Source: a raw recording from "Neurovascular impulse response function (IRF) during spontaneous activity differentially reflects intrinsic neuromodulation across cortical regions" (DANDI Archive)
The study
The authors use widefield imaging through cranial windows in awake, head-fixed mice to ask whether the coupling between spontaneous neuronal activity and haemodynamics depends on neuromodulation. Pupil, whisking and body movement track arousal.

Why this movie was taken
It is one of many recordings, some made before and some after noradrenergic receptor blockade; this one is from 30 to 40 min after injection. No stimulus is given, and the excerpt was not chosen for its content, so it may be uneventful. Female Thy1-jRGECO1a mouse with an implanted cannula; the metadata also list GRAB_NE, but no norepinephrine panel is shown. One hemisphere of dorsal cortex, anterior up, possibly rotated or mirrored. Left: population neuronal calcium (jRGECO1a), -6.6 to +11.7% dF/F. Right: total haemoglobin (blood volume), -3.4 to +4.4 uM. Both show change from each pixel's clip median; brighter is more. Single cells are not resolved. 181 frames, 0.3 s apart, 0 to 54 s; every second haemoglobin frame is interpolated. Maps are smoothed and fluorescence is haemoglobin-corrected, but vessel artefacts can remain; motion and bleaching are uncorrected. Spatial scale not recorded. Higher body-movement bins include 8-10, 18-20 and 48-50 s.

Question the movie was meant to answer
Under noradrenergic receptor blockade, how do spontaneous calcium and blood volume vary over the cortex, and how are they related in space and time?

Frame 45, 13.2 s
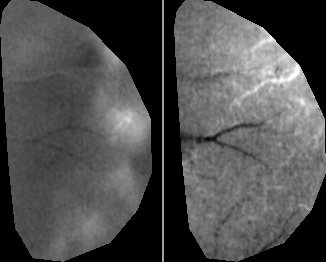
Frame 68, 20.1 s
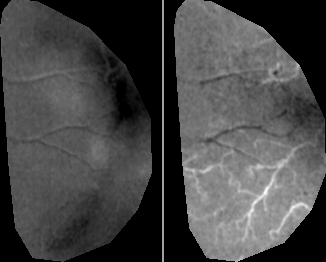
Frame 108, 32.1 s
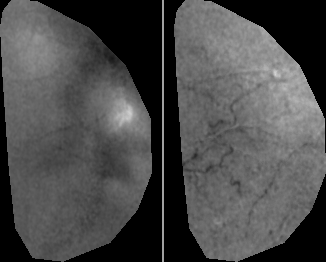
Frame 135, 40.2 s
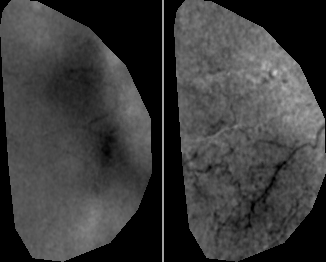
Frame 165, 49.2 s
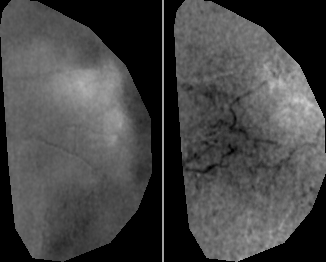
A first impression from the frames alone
The vascular response to a burst may depend on how full the arteries already are. Seen: the posterior burst at 35.4-35.7 s occurs over a dark, probably constricted tree, which becomes full by 36.9-37.2 s. A burst of similar look at 47.7-48.0 s occurs when the same tree is already mildly filled (full at 46.8 s), and little extra filling follows. The mid-lateral burst at 14.7-15.0 s, soon after all trees were full at 13.8 s, is also followed by little filling. Inference: vessel state (a dilation ceiling, a refractory period or vasomotion phase) may set the gain of coupling. A fixed response kernel would miss this, which could help explain why a common delayed response accounts for only about a quarter of the variance. Regression to the mean or linear overlap with the previous burst's undershoot would look the same, and there are only three events.

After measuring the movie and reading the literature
Vessels' starting state does not set burst response
After two of three bursts of brain activity the blood vessels filled less when they had just been full, but most of that swing happens without a burst too, and each of 16 bursts still left more blood than quiet moments with the same starting level, so the burst seems to add to an ongoing rhythm.

Not testable here, first: the comparison before and after blockade (power 0.01 in the baseline clip), and arterial diameter. One needed test went against a simple linear account: calcium alone predicts 1 of 3 events.

The three events are real. A +10.4% posterior calcium burst at 35.7 s was followed by the arterial tree going from -1.9 to +2.3 uM. A +9.7% burst at 48.0 s was followed by a fall to -1.1 and recovery to +0.7. A mid-lateral burst at 14.7 s was followed by a fall. But before the two weak events the vessels were already emptying.

If fullness reduces coupling, a burst should add less when the artery is full. If a burst merely adds to ongoing fluctuation, the same swing should appear in quiet times, with the burst's contribution on top. The second holds. In quiet times starting volume correlates at -0.89 to -0.93 with the next change, and posterior cortex refills by 3.9 uM from its 12.0 s trough with no local burst. Compared with quiet times of equal starting volume, 16 of 16 bursts in two regions show a positive excess (15 of 16 with a looser definition), including both weak events; the excess tends to grow with starting volume.

Three interaction tests agree in 2 of 2 clips with power, both from this mouse under blockade: burst size with starting volume, with recent dilation, and with descending phase (power for the last was not simulated). A gain loss of 0.5 per standard deviation would have been seen with power 0.95 and 1.00, but 0.2 with only about 0.5. Four other movies lack power. The 342 region-bursts cover 43 frames and are not independent; surrogates keep their spatial correlation.

With recent unexplained volume added, the mid-lateral fall is predicted (-1.9 against -2.2); the 48 s event remains 1.4 error SD too high. That residual, and one unpursued interaction in the arousal movie (1 of 12), stand against strict additivity. Interpolated frames and median subtraction cannot make these swings; choosing three events by eye from 54 s could make them look patterned.

Seen: additivity within power. Untested: what drives the 0.22 Hz fluctuation; coherence with calcium of 0.55 allows a neural part.

Nearest opened paper: Saka and colleagues, who showed linear superposition of evoked and ongoing blood volume. Only the spontaneous, awake, blockade setting is new. The source paper was not found; its record is silent.

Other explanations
(a) Ceiling or gain loss when arteries are full: for - events 2 and 3; against - no interaction in 2 of 2 powered clips, excess no smaller from high HbT, and the tree reached +2.9 uM elsewhere in the clip versus +1.8 before event 2. Gain loss of 0.2-0.3 per SD is not excluded. Probability 0.07.
(b) Refractory period after a dilation: for - events 2 and 3 follow a peak by about 1 s; against - null in 2 of 2 powered clips, power 0.98 and 0.97 for 0.5 per SD. Shorter or burst-size-specific versions untested. Probability 0.05.
(c) Linear calcium convolution alone: for - event 1 and the fall before event 2; against - misses events 2 and 3. Insufficient alone.
(d) Regression to the mean: r -0.89 to -0.93 between start and change in quiet times. This is the statistical form of the best explanation, not a separate mechanism.
(e) Artefact: residual haemoglobin in calcium, motion, HbT interpolation, clip-median subtraction or excerpting. Vessel-edge doublets are visible, but broad patches and whole-tree filling are not doublets. Interpolation smooths HbT and median subtraction only shifts it; neither makes a 4 uM swing. A 54 s excerpt with events picked by eye can easily make three events look patterned. As sole cause under 0.05; selection is a likely contributor to the apparent pattern.

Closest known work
Nearest: PMC3488699 (Saka, Berwick & Jones 2012; opened). Evoked HbT responses in anaesthetised rodents depend on phase and size of pre-stimulus HbT; descending phase gives smaller responses; null-trial comparison indicates linear superposition. Same: dependence on pre-event HbT, additive account. Differs: whisker stimulation, anaesthesia, no neural recording. Left as new here: only that spontaneous bursts under adrenergic blockade in one awake mouse behave alike, with calcium measured. It cites Saka 2010 (not opened).
PMC4922613 (passages): awake visual cortex haemodynamics as local plus global sum; multiplicative interaction left open.
PMC11023696 (passages): awake mouse vasomotion driven at 0.25 Hz, and stimulation may alter the phase of ongoing vasomotion; no burst-gain test in passages seen.
PMC13138759 (passages): model in which vasodilation depends on vessel tone; simulation.
PMC7758068 (passages): sleep dilations far exceed awake ones, so awake arteries need not be near a ceiling.

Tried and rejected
Separate kernel per region: cross-validated R2 0.17 main, 0.42 same mouse at 80-90 min, negative in the other four; adding 5 spatial components did not help. A shared kernel was used instead (in-sample median R2 0.31; not cross-validated, and surrogates use this in-sample fit).
Calcium-only linear model as the full account: rejected.
Raw terciles (2.02 SD rise from low HbT, -0.65 from high) look like the claim; surrogates and quiet times do the same.
Interaction among bursts only: imprecise; main 0.09, others 0.01, -0.30, 0.24, 0.05, -0.65, all inside their nulls.
Measurements leaning toward the claim or against additivity: other4 null-subtracted difference +1.55 (low minus high; null -0.87 to 1.85), in the claimed direction but inside a null from a clip without power; other2 interaction -0.10, p 0.095 (power 0.21); event 2 residual; in rec_16137899 the q x slope term 0.35 exceeds its null (-0.17 to 0.20), 1 of 12 interaction terms in a check, a departure from additivity not pursued.
Arterial diameter was not measured; HbT in an artery mask stands in.

